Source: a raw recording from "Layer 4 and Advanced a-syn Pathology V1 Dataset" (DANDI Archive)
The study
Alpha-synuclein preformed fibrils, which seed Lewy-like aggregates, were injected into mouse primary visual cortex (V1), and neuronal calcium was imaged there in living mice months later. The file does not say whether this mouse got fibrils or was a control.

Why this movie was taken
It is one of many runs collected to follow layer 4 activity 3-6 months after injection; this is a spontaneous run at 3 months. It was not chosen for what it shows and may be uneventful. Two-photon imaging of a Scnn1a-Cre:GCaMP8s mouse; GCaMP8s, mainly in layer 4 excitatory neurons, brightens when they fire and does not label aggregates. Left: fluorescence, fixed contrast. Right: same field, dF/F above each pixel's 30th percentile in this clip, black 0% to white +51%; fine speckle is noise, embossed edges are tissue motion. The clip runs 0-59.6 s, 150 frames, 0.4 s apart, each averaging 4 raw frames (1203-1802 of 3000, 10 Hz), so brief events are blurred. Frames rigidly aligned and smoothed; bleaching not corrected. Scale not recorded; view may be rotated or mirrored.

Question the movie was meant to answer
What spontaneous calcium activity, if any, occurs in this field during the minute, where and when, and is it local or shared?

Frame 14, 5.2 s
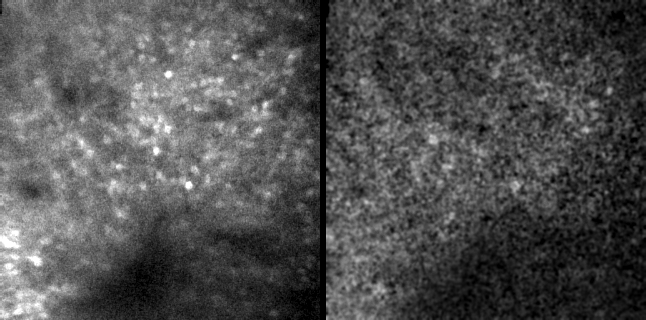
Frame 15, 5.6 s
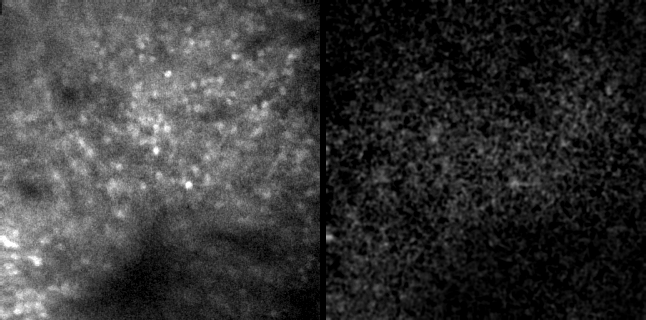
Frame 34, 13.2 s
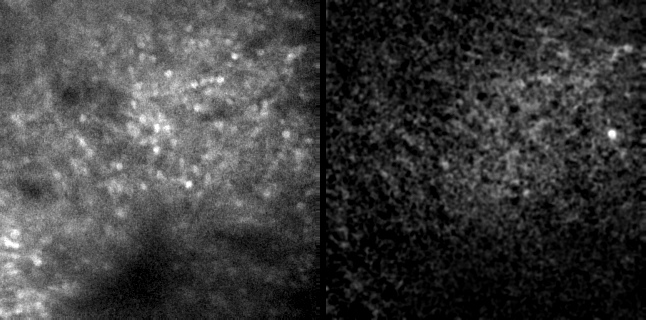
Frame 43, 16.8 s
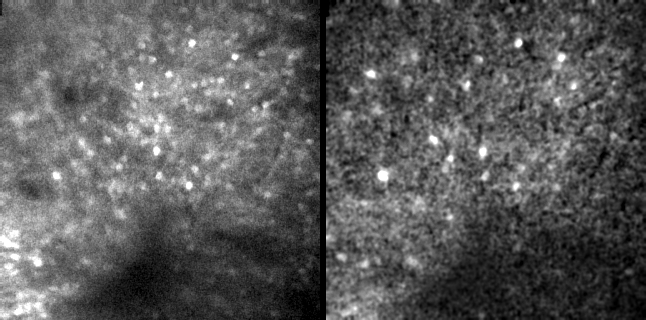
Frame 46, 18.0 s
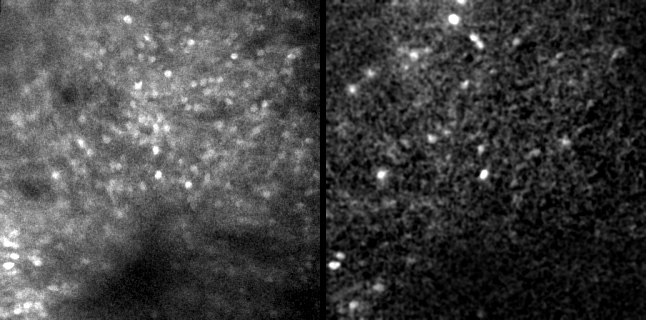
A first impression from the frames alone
One layer 4 cell lights up in shared rise after shared rise: a candidate 'chorister' cell. By position, what looks like the same soma stands out above the haze at 5.2, 16.8, 32.8, 40.8, 47.2-47.6 and 53.6-54.4 s. Each of these is a broad haze rise or the frame just after one. It outlasts the haze at 42.0 and 47.6 s, so it is not only haze laid over the soma. The notes describe some of these events separately, and the summary's list of recurring cells omits this one. Cells strongly coupled to population activity are known in mouse V1. If this is one, its firing would show that part of the contested haze is neural. Against this, it is bright at rest, so small focus or alignment changes could affect it.

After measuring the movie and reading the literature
One V1 cell joins some shared brightness rises
One bright cell in mouse visual cortex flashes six times in a minute, each time at a field-wide rise in brightness, but it skips 7 of 13 such rises, and when the same cell is found again two months later in a different kind of run its flashes are not detectably linked to them.

The first reader saw one soma brighten in shared rise after shared rise. The events are real, but the claim must be narrowed: the cell joins 6 of 13 field-wide rises and misses 7, including a large one at 13.6 s.

Six transients peak at 5.2, 16.8, 33.2, 41.2, 47.6 and 54.0 s. They form a soma-sized spot at one position, rise within about two frames and decay over 1-2 s. After 41.2 s and at 47.6 s the cell stays bright when the haze has gone.

Two display effects could mislead. The left panel clips this cell's core at white, and the core fails the coupling test. The right panel clips at zero, so noise grows with haze. The unclipped rim of the soma avoids both. It rises at all six joined peaks and none of the seven missed, and is the most haze-coupled of 250 somata, above every familywise shift (r 0.40, null maximum 0.39). A wider rim agrees more weakly (p=0.038), and its event-timing test, with only two events detected, does not (p=0.127).

Is it optical? Ninety-three other bright somata show no median excess at these peaks; the target exceeds their 95th percentile at five of six. Residual lateral shift does not explain it. Against this, the haze behaves largely as a whole-image gain change, and regressing that out removes the coupling. The regressor nearly duplicates the haze, so this does not settle it, and axial motion cannot be tested. I infer firing; its cause is untested.

The reader hoped this would show that haze is neural. One cell cannot. Across 232 unclipped cells, upward events (66) exceed downward ones (9) and follow haze, but the downward ones also correlate weakly with it. Partly neural haze is likely, not proven.

'Chorister' implies a lasting trait. The same cell is recognisable in this mouse's 5-month grating run (match r 0.95), where coupling is not significant: rank 22 of 87, p=0.14, or p=0.34 from the left panel. The different condition and short clip mean the trait is unsupported, not disproved. Other coupled cells exist in this and three of four other movies, by an approximate count.

Graded population coupling in mouse V1 is established; the nearest paper I opened is PMC6557841, with PMC7224697 and PMC5519560. What remains is one further example. The record does not report it, no source paper was found, and fibril status is unknown, so nothing follows about pathology.

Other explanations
1. Axial focus, motion or gain change acting on a bright soma (about 0.12). For: haze is largely multiplicative (gain r 0.86), and the gain regression removes the coupling; motion embossing at 40.8 s. Against: gain alone gives no excess over the surround; 93 bright somata show none; residual xy shift correlates only 0.05 and -0.21 with the excess; excess persists after the haze falls. Missing test: z-stack; an axial shift affecting mainly this cell is not excluded.
2. Chance overlap of an active cell with frequent peaks (about 0.1). For: 13 peaks in 60 s, six events, one event-timing test p=0.127. Against: familywise rim test, 0 of 133 shifts.
3. Haze laid over the soma (<0.03). Against: local subtraction; no excess at 7 of 13 haze peaks, including the large one at 13.6 s.
4. Several neighbouring somata (<0.03). Against: coincident footprints in the five events measured; the sixth (47.6 s) is a compact spot at the same place by eye (frame 120).

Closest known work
Nearest: PMC6557841 (opened by passages): two-photon calcium imaging of awake mouse V1; excitatory cells span 'weakly network-coupled soloists to strongly coupled choristers' in spontaneous activity. Same: V1, spontaneous, graded coupling. Differs: L2/3, cell-to-cell correlation, many fields, no fibrils. Left as new: only one example from a Scnn1a field, measured against the diffuse signal, in a fibril-study mouse of unknown treatment.
PMC7224697 (opened by passages): population-coupling distribution over about 15,000 mouse visual-cortex excitatory cells; uses somatic population activity with stimuli. It cites Okun et al. 2015, which my searches did not return and I did not open.
PMC5519560 (opened by passages): coherent neuropil in V1 L2/3 and weaker but non-zero neuropil-to-cell correlation; closest to soma versus haze; gratings, L2/3.
PMC9512619 (opened by passages): fidget-related responses across visual areas, Scnn1a line included; a possible behavioural cause, untestable here.
PMC8643497 (opened by passages): striatal fibrils raise spontaneous activity and whisking-linked correlation in S1 L2/3; different area, layer and stage.
PMC13171287 (abstract only): choristers and cortical state in macaque V1/V4.

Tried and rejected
Left core: white clipping (17%); its test was negative (r1 0.09, maxstat p=1), replaced by the rim. Right-panel shift tests and right-panel co-active counts: zero-clipping makes noise rise with haze, so they are secondary. Wider rim event timing: p=0.127. Gain-regressed coupling: absent, judged over-corrected but reported. Negative-event control: correlates with haze, r 0.29. Finding the cell in rec_16238987: failed.

Could processing have made it? Averaging of 4 frames blurs timing, so 'one frame later' is only about 0.4 s and may reflect slow decay. The 30th-percentile baseline and zero clip shape the right panel but cannot create the unclipped left-rim events. Rigid alignment leaves residual and axial motion. A 60 s excerpt of 300 s limits any claim of recurrence. Not testable: 10 Hz frames, z-stack, behaviour, fibril status.

